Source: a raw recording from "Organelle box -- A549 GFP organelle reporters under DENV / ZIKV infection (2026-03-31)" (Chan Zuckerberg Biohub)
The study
Live A549 human lung adenocarcinoma cells, each well carrying one GFP-tagged organelle marker, were imaged in 3D every 6 h on a spinning-disk confocal in four conditions: two uninfected replicate wells, Dengue virus and Zika virus. The collection allows organelles to be compared with and without infection.

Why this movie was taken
It is one uninfected control field, from well B5, among 36 filmed with this marker (18 uninfected, 9 Dengue, 9 Zika). It was not chosen for any event. Left, grey: GFP-tagged CLTA, a marker for clathrin-coated vesicles, as a maximum projection that may not span the whole cell depth; gamma 0.7, fixed contrast, brightest parts can saturate. Right, grey: one plane of label-free phase reconstructed from brightfield. Scale 0.352 µm per pixel. Only 4 frames, at 0, 6, 12 and 18 h after the first; in the infected wells filming began a few hours after virus was added. Cells can move, divide or detach unseen between frames. Bleaching, drift and focus are uncorrected. Machine-predicted nucleus and membrane channels are not shown.

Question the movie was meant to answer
Without virus, how are the CLTA signal and the cells' shape, number and arrangement distributed over 18 h, and does anything change, as a baseline for the infected wells?

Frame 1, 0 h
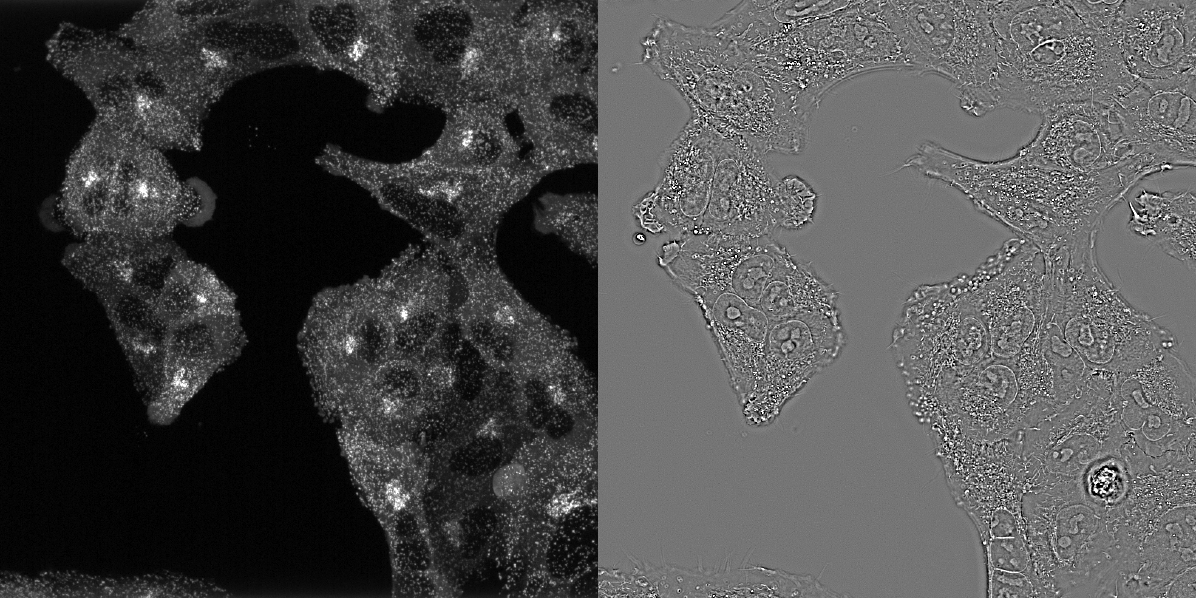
These A549 cells, an epithelial line, carry GFP on clathrin light chain A, a subunit of the three-legged triskelia that assemble into cages around budding membrane. At the plasma membrane, adaptors recruit clathrin to pits that internalise receptors; at the trans-Golgi network and endosomes, clathrin coats carriers that sort cargo, including enzymes bound for lysosomes. In other cells a coated pit lasts about a minute and flat plaques a few minutes [PMC2731173], so frames 6 h apart report the steady-state distribution of clathrin, not single vesicles. Zika and Dengue are commonly reported to enter by clathrin-mediated endocytosis, but the route varies: in A549 cells Dengue-2 entry was clathrin-dependent, while blocking the clathrin route raised Dengue-3 yield [PMC4607419]. This uninfected field shows what the pathway and the culture do without virus.

The cells look well spread and engaged in normal traffic: CLTA puncta cover their bodies out to the free edges, probably a mix of coated pits and endosomal coats, while most cells also hold a bright cluster beside a dark nucleus, probably at the trans-Golgi. Two neighbouring cells on the left arm of the sheet each push out a ruffled, curled protrusion, on opposite sides. These hold diffuse CLTA with few puncta, suggesting soluble clathrin has filled actin-driven ruffles without much coat assembly. The cells form a sheet whose two arms, joined by a bridge of cells, enclose a wide bay; about 43% of the field is open substrate, leaving room to spread. One compact, highly refractile round body with diffuse CLTA, over the lower sheet, is probably a dying cell, though mitotic rounding is not excluded.

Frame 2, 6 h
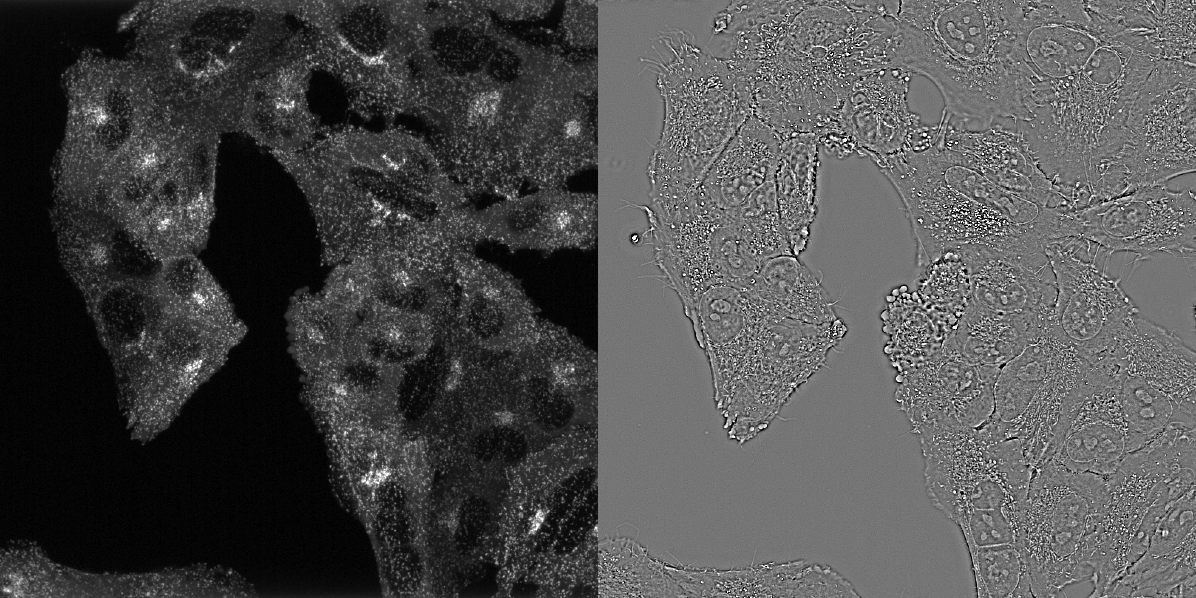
The culture is closing its open substrate by spreading and migration while clathrin traffic keeps its layout. Cells of the upper bridge and right sheet have moved into the head of the bay and met there, shortening it and pinching off a small hole of about 190 µm²; at the right, a cell has stretched across its gap to meet the sheet. Open substrate falls from 43% to 33% of the field. Actin-driven protrusion probably powers this, though growth may contribute. CLTA puncta still cover the spread cells and most perinuclear clusters persist, some curving along the nucleus, so coat assembly has kept pace with shape change.

The left arm's ruffled protrusions are gone, showing that they were transient. At the right sheet's margin, which already carried a row of small blebs, blebbing is now heavier and covers two compact, thick cells lying side by side, each with its own faint CLTA cluster. The blebs hold diffuse CLTA without puncta, as expected if membrane lifts off the actin cortex and fills with cytosol. A cell newly lodged at the bay's head blebs too. The pair could be daughters of an unseen division that have not yet respread; early apoptosis also remains possible, though puncta and clusters in the cell bodies argue against advanced death. The round body is gone; its size, roughly 12 µm, favours a dying cell that detached, but its fate went unseen.

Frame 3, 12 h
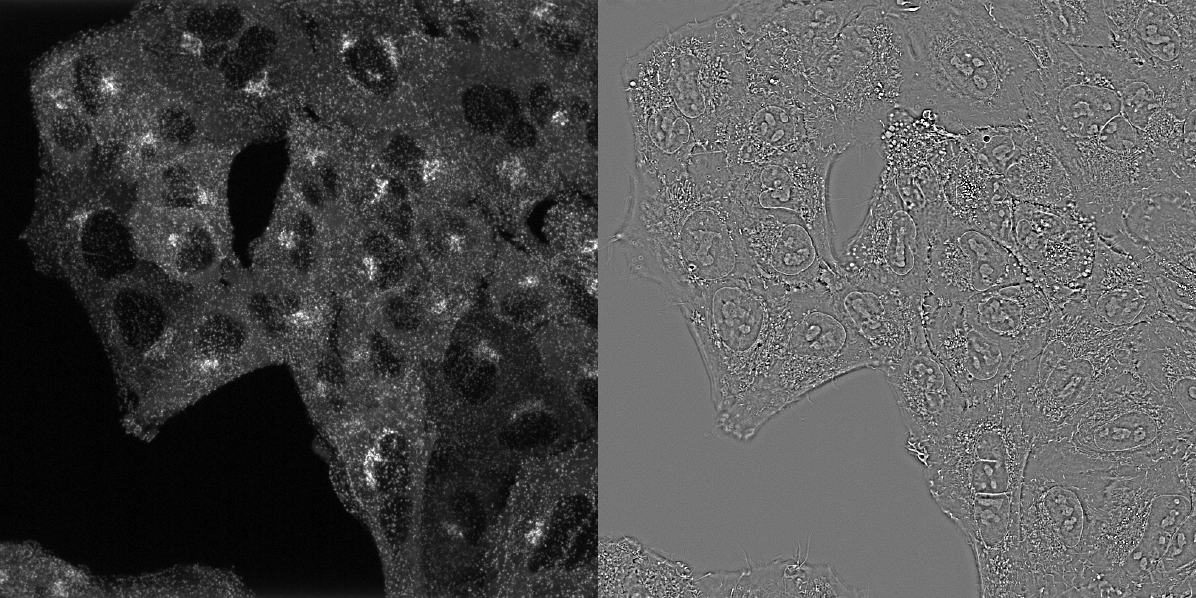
The two arms of the sheet have now met across the mouth of the bay, making the culture more continuous. They were already joined at the bay's head; now the left arm's corner cell has met the right sheet as well, leaving an enclosed, tapered hole of about 520 µm². The smaller hole above it has filled and the right-hand gap has shrunk to a notch. The left arm's outer flank has also spread outward by roughly 10 µm with thin, smooth lamellae. Open substrate falls to 24% of the field. Active protrusion probably drives this, with some contribution from proliferation: the left arm appears to hold more nuclei, but division was not seen. Below the new join, the smooth concave free edge suggests actomyosin tension between anchored cells.

The heavily blebbing margin now holds spread cells with intact nuclei and no corpse is visible, so the blebbing probably did not end in death. The cells there could be the same ones respread or neighbours that replaced them: deeper in the sheet lies a compact cell with a beaded outline that could be one of the blebbing cells, displaced. Blebs remain above the hole. On the lower margin a new crumpled fold holds diffuse CLTA with few puncta, so it is probably a membrane ruffle like those at 0 h. CLTA keeps its puncta and compact perinuclear clusters across the join, so the coat distribution survives large rearrangement without virus.

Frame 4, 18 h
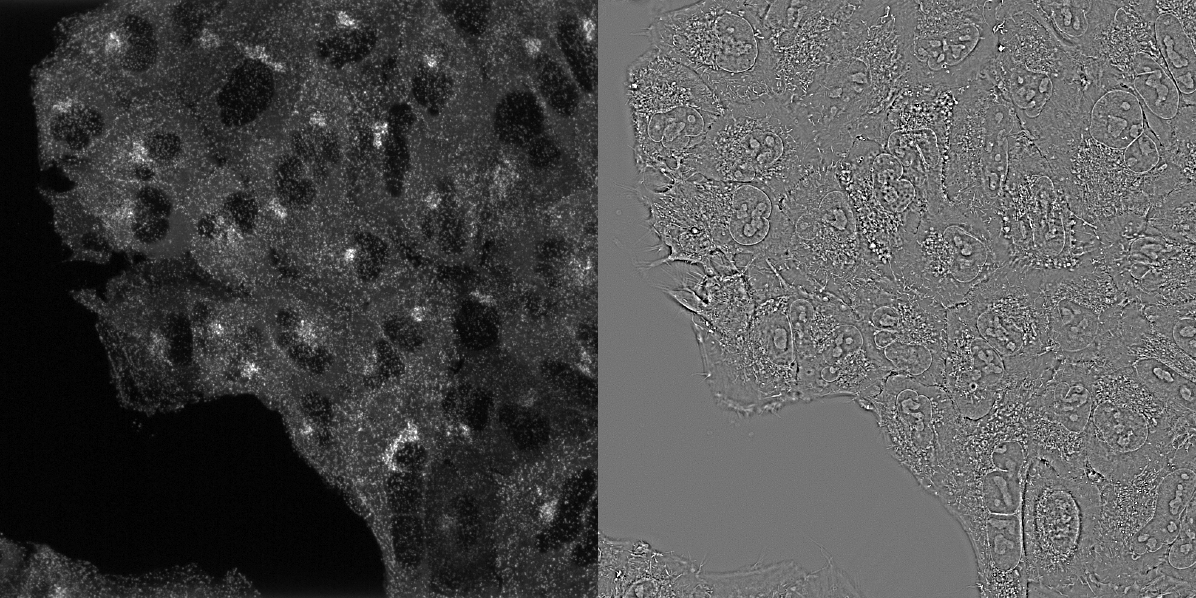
The sheet has sealed its interior: cells now cover the tapered hole and the right-hand notch. Cells crawling in or a contracting actomyosin cable could each close such a gap, and 6 h sampling cannot separate them. Below the join, the concave edge has filled partway, and the ruffle on the lower margin has gone. Compact cells outlined by bead-like blebs persist within the sheet near the former hole and to its right, so blebbing has continued beside healthy-looking neighbours.

The left margin goes the other way. Midway down it, the thin lamella has withdrawn, mostly by about 7 to 13 µm but by about 30 µm in one cleft, giving up roughly 500 µm². It leaves ragged edges, spiky processes resembling retraction fibres, and clefts between neighbours, probably because contraction pulled against remaining adhesions. Spreading here is therefore reversible, and net closure nearly stops: open substrate falls only from 24% to 23% of the field.

In the lower right, one cell's nuclear region now has a thick, refractile outline and coarse contents without distinct nucleoli. This could be early prophase, or organelles crowding over the nucleus; the cell body is still spread, and no mitotic figure is clear. CLTA still forms dispersed puncta and mostly compact perinuclear clusters, though both are dimmer than at 0 h. The uninfected baseline is thus a stable clathrin layout within a moving, increasingly continuous sheet.

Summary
Clathrin light chain A reports two sites of traffic in these A549 cells: dispersed puncta, probably plasma-membrane pits and endosomal coats, and a perinuclear cluster, probably trans-Golgi. In other cells, coated pits typically turn over within about a minute, so the repeated pattern reflects continual renewal while the cells remodel their sheet.

At 0 h two joined arms of cells bordered a wide bay, with transient ruffled protrusions and one compact round body, probably dying. By 6 h that body had gone, cells had met at the bay's head, and blebbing had intensified over a compact pair of cells at the right sheet's margin. By 12 h the arms had met across the bay's mouth around a tapered hole, and spread cells occupied the formerly blebbing margin. By 18 h the interior gaps had closed, while part of the left margin had withdrawn into ragged processes and clefts. Open substrate fell from 43% to 33%, 24% and 23% of the field. Protrusion and actomyosin tension probably drove closure, with proliferation possibly contributing. CLTA kept both pools throughout.

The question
The movie answers this partly. All four frames show CLTA as dispersed puncta plus mostly compact perinuclear clusters that vary between cells, with no field-wide redistribution. Puncta density is steady, but puncta stand about 20% less bright above their surroundings by 18 h and the brightest clusters are also dimmer. Puncta dim by a similar 20 to 25% in three other uninfected fields and in one Dengue and one Zika field, so this decline should not be read as infection; bleaching or culture age could cause it. Arrangement changes clearly: the bay narrows at 6 h, closes into a hole by 12 h and is sealed by 18 h. Shape also varies, through spreading, ruffling, blebbing and retraction. Nuclei rise from roughly 26 to nearly 40 by eye, about as much as the covered area, so added cells could account for most of the coverage without each cell enlarging; division and entry from outside the field cannot be separated. Six-hour sampling misses coat dynamics and cell fates. One field cannot set the baseline's variability; infected wells should be compared at matched time and confluence.

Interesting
1. The cells closed enclosed gaps while the lower right sheet's margin and most of the separate lower-left cell edge advanced little, about 10 µm or less in 18 h. In other epithelia, concave edges close by purse-string contraction and convex edges by crawling [PMC12527913], so enclosure may favour a cable or simply let protrusions meet. The contrast is clear, the mechanism uncertain. Film F-actin and myosin every few minutes, with and without myosin II or Arp2/3 inhibition.

2. Two compact cells at the right sheet's margin blebbed heavily at 6 h, yet spread cells with intact nuclei held that site at 12 h, and compact bead-bordered cells lay within the sheet at 12 and 18 h. This could be reversible cortical detachment, perhaps after division, which matters if blebbing is scored as viral damage. My confidence is modest, because replacement is possible. Track nuclei with a caspase reporter and a cortex marker.

3. A cell near the lower margin appears to keep an unusually extended, bright perinuclear CLTA cluster through all four frames, among the two brightest in the field each time. Beside it lie three abutting nuclear profiles, apparently in the same cell, so it is probably multinucleate or has a deeply lobed nucleus. A larger cell with more genome copies could carry a larger trans-Golgi; higher expression is the alternative. Its identity across frames is probable; the cause is a guess. Track it with TGN46, total CLTA, a membrane marker and DNA-content measurements.

